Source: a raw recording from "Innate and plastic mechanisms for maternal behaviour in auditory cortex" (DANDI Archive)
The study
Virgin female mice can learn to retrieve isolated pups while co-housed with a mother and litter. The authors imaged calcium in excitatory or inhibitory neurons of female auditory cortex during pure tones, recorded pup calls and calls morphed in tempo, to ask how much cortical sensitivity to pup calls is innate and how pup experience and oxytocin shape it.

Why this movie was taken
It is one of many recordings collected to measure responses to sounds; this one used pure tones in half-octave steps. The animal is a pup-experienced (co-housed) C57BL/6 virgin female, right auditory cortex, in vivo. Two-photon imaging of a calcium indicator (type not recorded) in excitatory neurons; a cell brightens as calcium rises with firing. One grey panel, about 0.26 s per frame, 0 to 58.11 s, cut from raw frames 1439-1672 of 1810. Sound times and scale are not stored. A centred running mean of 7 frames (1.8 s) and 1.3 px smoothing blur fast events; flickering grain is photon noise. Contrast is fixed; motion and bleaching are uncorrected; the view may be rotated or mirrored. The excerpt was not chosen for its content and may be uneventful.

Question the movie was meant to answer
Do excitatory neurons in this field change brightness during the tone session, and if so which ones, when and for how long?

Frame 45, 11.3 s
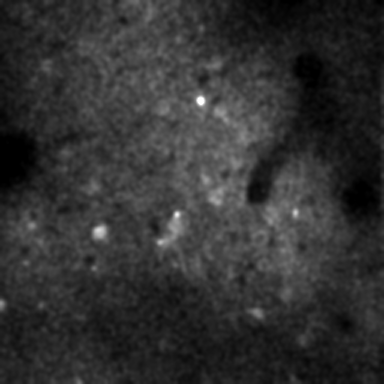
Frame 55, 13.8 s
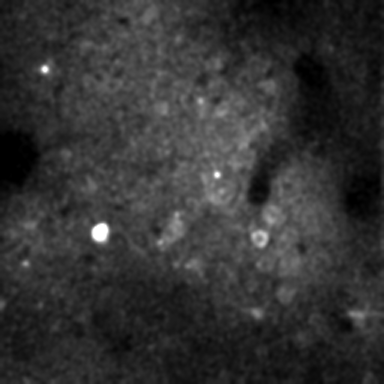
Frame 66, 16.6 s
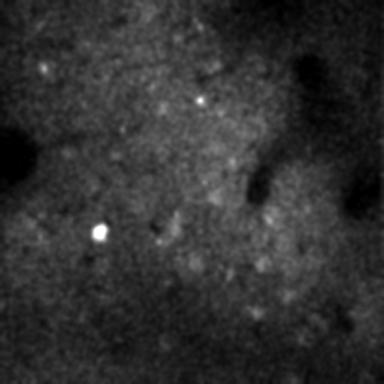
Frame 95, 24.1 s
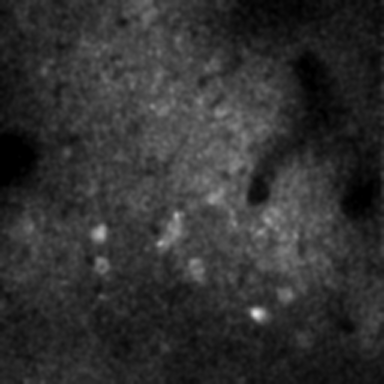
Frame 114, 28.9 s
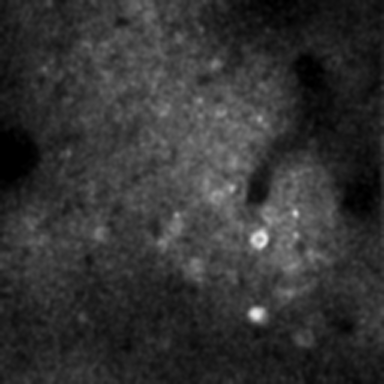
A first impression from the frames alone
The vessel-end neuron bursts both with and without its apparent neurites. Seen: during the weak transient near 8 to 10 s, three puncta light up (one along the vessel, one left of the vessel end, one right of the soma). The same three, plus a fourth, flash with the strong burst at 28.9 to 29.7 s. Yet at 13.1 to 13.8 s and 49.7 to 51.5 s, when this soma is a bright or saturated ring, the puncta are absent or barely above neuropil. Punctum brightness therefore does not follow somatic brightness: a faint somatic event comes with puncta and two strong ones come without. Inference: the puncta may belong to a separate axon or dendrite that is sometimes co-recruited. Alternatively, spikes may invade this cell's branches only in some bursts, or branch-specific input may drive only some bursts. This weakens the summary's suggestion that they are simply the soma's neurites. A small focal difference between events is the main alternative.

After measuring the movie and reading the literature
Bright dots near a neuron often flash separately
Five bright dots around one auditory cortex neuron often flash with it in one recording, but in a second recording of the same spot they flash apart from it and stay near noise when it is active, so at least three of them probably belong to other nerve fibres.

The question is whether small bright puncta around one excitatory neuron are its own neurites. What would settle it, a z-stack or tracing, does not exist here, and no confirmed branch of this cell was found as a control. The answer is therefore an inference from timing in one cell, five puncta and two one-minute excerpts.

The core observation holds. After small drift was removed, a weak somatic event at 8-10 s comes with P1, P2 and P3, while stronger ones at 13-14 s and 49-51 s leave P3 at noise and P1 at or near it. Two details fail: P3 rises about 2 s after P1 and P2, and P2 is clearly active at 50.2 s.

The main movie alone argues for coupling. Of 12 punctum peaks, 9 fall with the soma active, and 14 of 30 event-punctum pairs exceed the control 95% level. P1 and P2 peak only with the soma there. But all the puncta share one burst near 29 s, when another soma, two patches and the background also brightened.

A second recording of the same field, rec_15980491, is the better test. All 6 punctum peaks fall outside the soma's five events, with the soma at 28 or less in 5 of 6 and 89 in the other. At the five somatic events, 22 of 25 punctum readings stay below the control 95% level and three pass it narrowly. Correlation with the soma is -0.27 to 0.05. Against this, without ring subtraction P2 has a peak just under the control level during the largest burst.

I conclude that P3, P4 and P5 are probably other neurites (0.85-0.9), and P1 and P2 more likely than not (0.7). P1 and P2 correlate in both recordings and may be one neurite. Why so much fired together at 29 s is untested, since sound times are missing.

Depth is not excluded as a minor factor. Two of five bursts in rec_15980491 have low local texture match, but the other three match normally around P3-P5 and still leave those puncta at or near noise. Averaging blurs order within about a second, and short excerpts give few events; neither creates isolated spots at the same places in two recordings.

In traced pyramidal neurons somatic events often fail to reach distal tufts, while dendrite-only events are rare, and overlapping dendrites are a named pitfall (PMC6974354; PMC6821494). Fibres of other cells crossing the plane are expected. The source paper could not be opened. This corrects a reading of this movie but is biologically ordinary.

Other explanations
1. The puncta are this neuron's branches, invaded only in some bursts or driven by local input. For: 9 of 12 main-movie punctum peaks fall with the soma active; P1-P4 join the 28.8 s burst within about a frame; P2 fits best. Against: 22 of 25 readings at noise in rec_15980491's somatic events and 6 of 6 punctum peaks outside them. Probability 0.3 for P1-P2, 0.1-0.15 for P3-P5.

2. Depth shift between events. For: local texture is lower in the main 29 s burst (0.723; others 0.746-0.775). In rec_15980491, two of five somatic events (22.3 and 31.7 s) sit at the 5th percentile of windows in the P3-P5 region (0.79), and around P1 31.7 s is below it (0.70 against 0.71). Against: the other three (0.5, 2.8, 27.1 s; soma 392-733) have normal texture in that region (0.84-0.88) and still show P3-P5 at or near noise; P4 is brightest in a window with lower texture still (0.75); puncta flash at separate times. The proxy is not calibrated against a known z step and real activity lowers it. Probability 0.07 as the main cause; a minor part is not excluded.

3. Noise, halo, saturation or processing. The 7-frame mean (5 in rec_15980491) blurs order within about 1 s, can merge brief events and lowers small ones; display clipping hides the soma's true peak at 29 s. It cannot make isolated spots 4-6 times the control level at the same place in two recordings. The excerpts (228-230 frames) give few events and can exaggerate or hide coupling. Ring choice changes marginal readings but not the main ones. Probability 0.02.

4. Shared sound or state input at 29 s. Part of the best explanation; untestable without sound times.

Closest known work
Nearest opened: PMC6974354 (passages), Francioni 2019, V1 layer 5. About 40% of somatic transients attenuate before the distal tuft while almost all tuft events are seen in the soma; overlapping dendrites of other neurons are named as a pitfall. Same: somatic events without neurite signal, and that pitfall. Differs: traced single neurons; here puncta also fire without the soma, the direction reported as rare. Left as new: only that this field is an instance.
PMC6821494 (passages): Kerlin 2019. Most dendritic transients coincide with global events; independent events are rarer in L2/3 than in L5 tufts. Differs: anatomy known.
PMC12121936 (passages): subcellular toolbox. Separate ROIs of one neuron can lie far apart and are grouped by correlation (r about 0.8), with z motion as a hazard. Same: the logic behind P1-P2 (0.81, but only 0.48 in the second movie). Differs: CA1 axons.
PMC6664352 (passages): review; boutons of one neuron vary more than 10-fold in their response to one spike, and neuropil contaminates somatic signals. The bouton variability leaves room for rival 1.
PMC5614559 (abstract only): heterogeneous tuning of thalamic axons in mouse auditory cortex; a different, separately labelled population.
PMC8815790 (abstract only): neighbouring and background sources contaminate cell traces.

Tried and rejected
1. A possible positive control: a spot at (328.5,239) follows the soma in rec_15980491 (r 0.66, circular-shift p 0.005). In the main movie r is 0.06 and it stays at noise at 49-51 s. Rejected. So I have no confirmed neurite of this soma to prove that its branches would be visible, and one minute of co-firing can mislead.
2. A thin line leaving the soma in the 22 s burst of rec_15980491: its trace tracks the soma weakly (r 0.15, p 0.168; main 0.27, p 0.079). Not used.
3. Deconvolving the 7-frame mean: noisy; order within about 1 s is not secure.
4. Active-pixel count in the 29 s burst (1071 against a median of 458): dominated by saturated somata, not used.
5. Whole-movie correlation with the soma in the main movie (P1 0.55, P2 0.66, P3 0.38, P4 0.39, P5 0.21; circular-shift p 0.063, 0.005, 0.053, 0.005, 0.09). P2 and P4 are significant, against me; the values depend mostly on the 29 s burst.
6. My first draft gave P1-P2 0.8 and called rec_15980491 bursts simply dark; the event counts lowered the first and qualified the second.

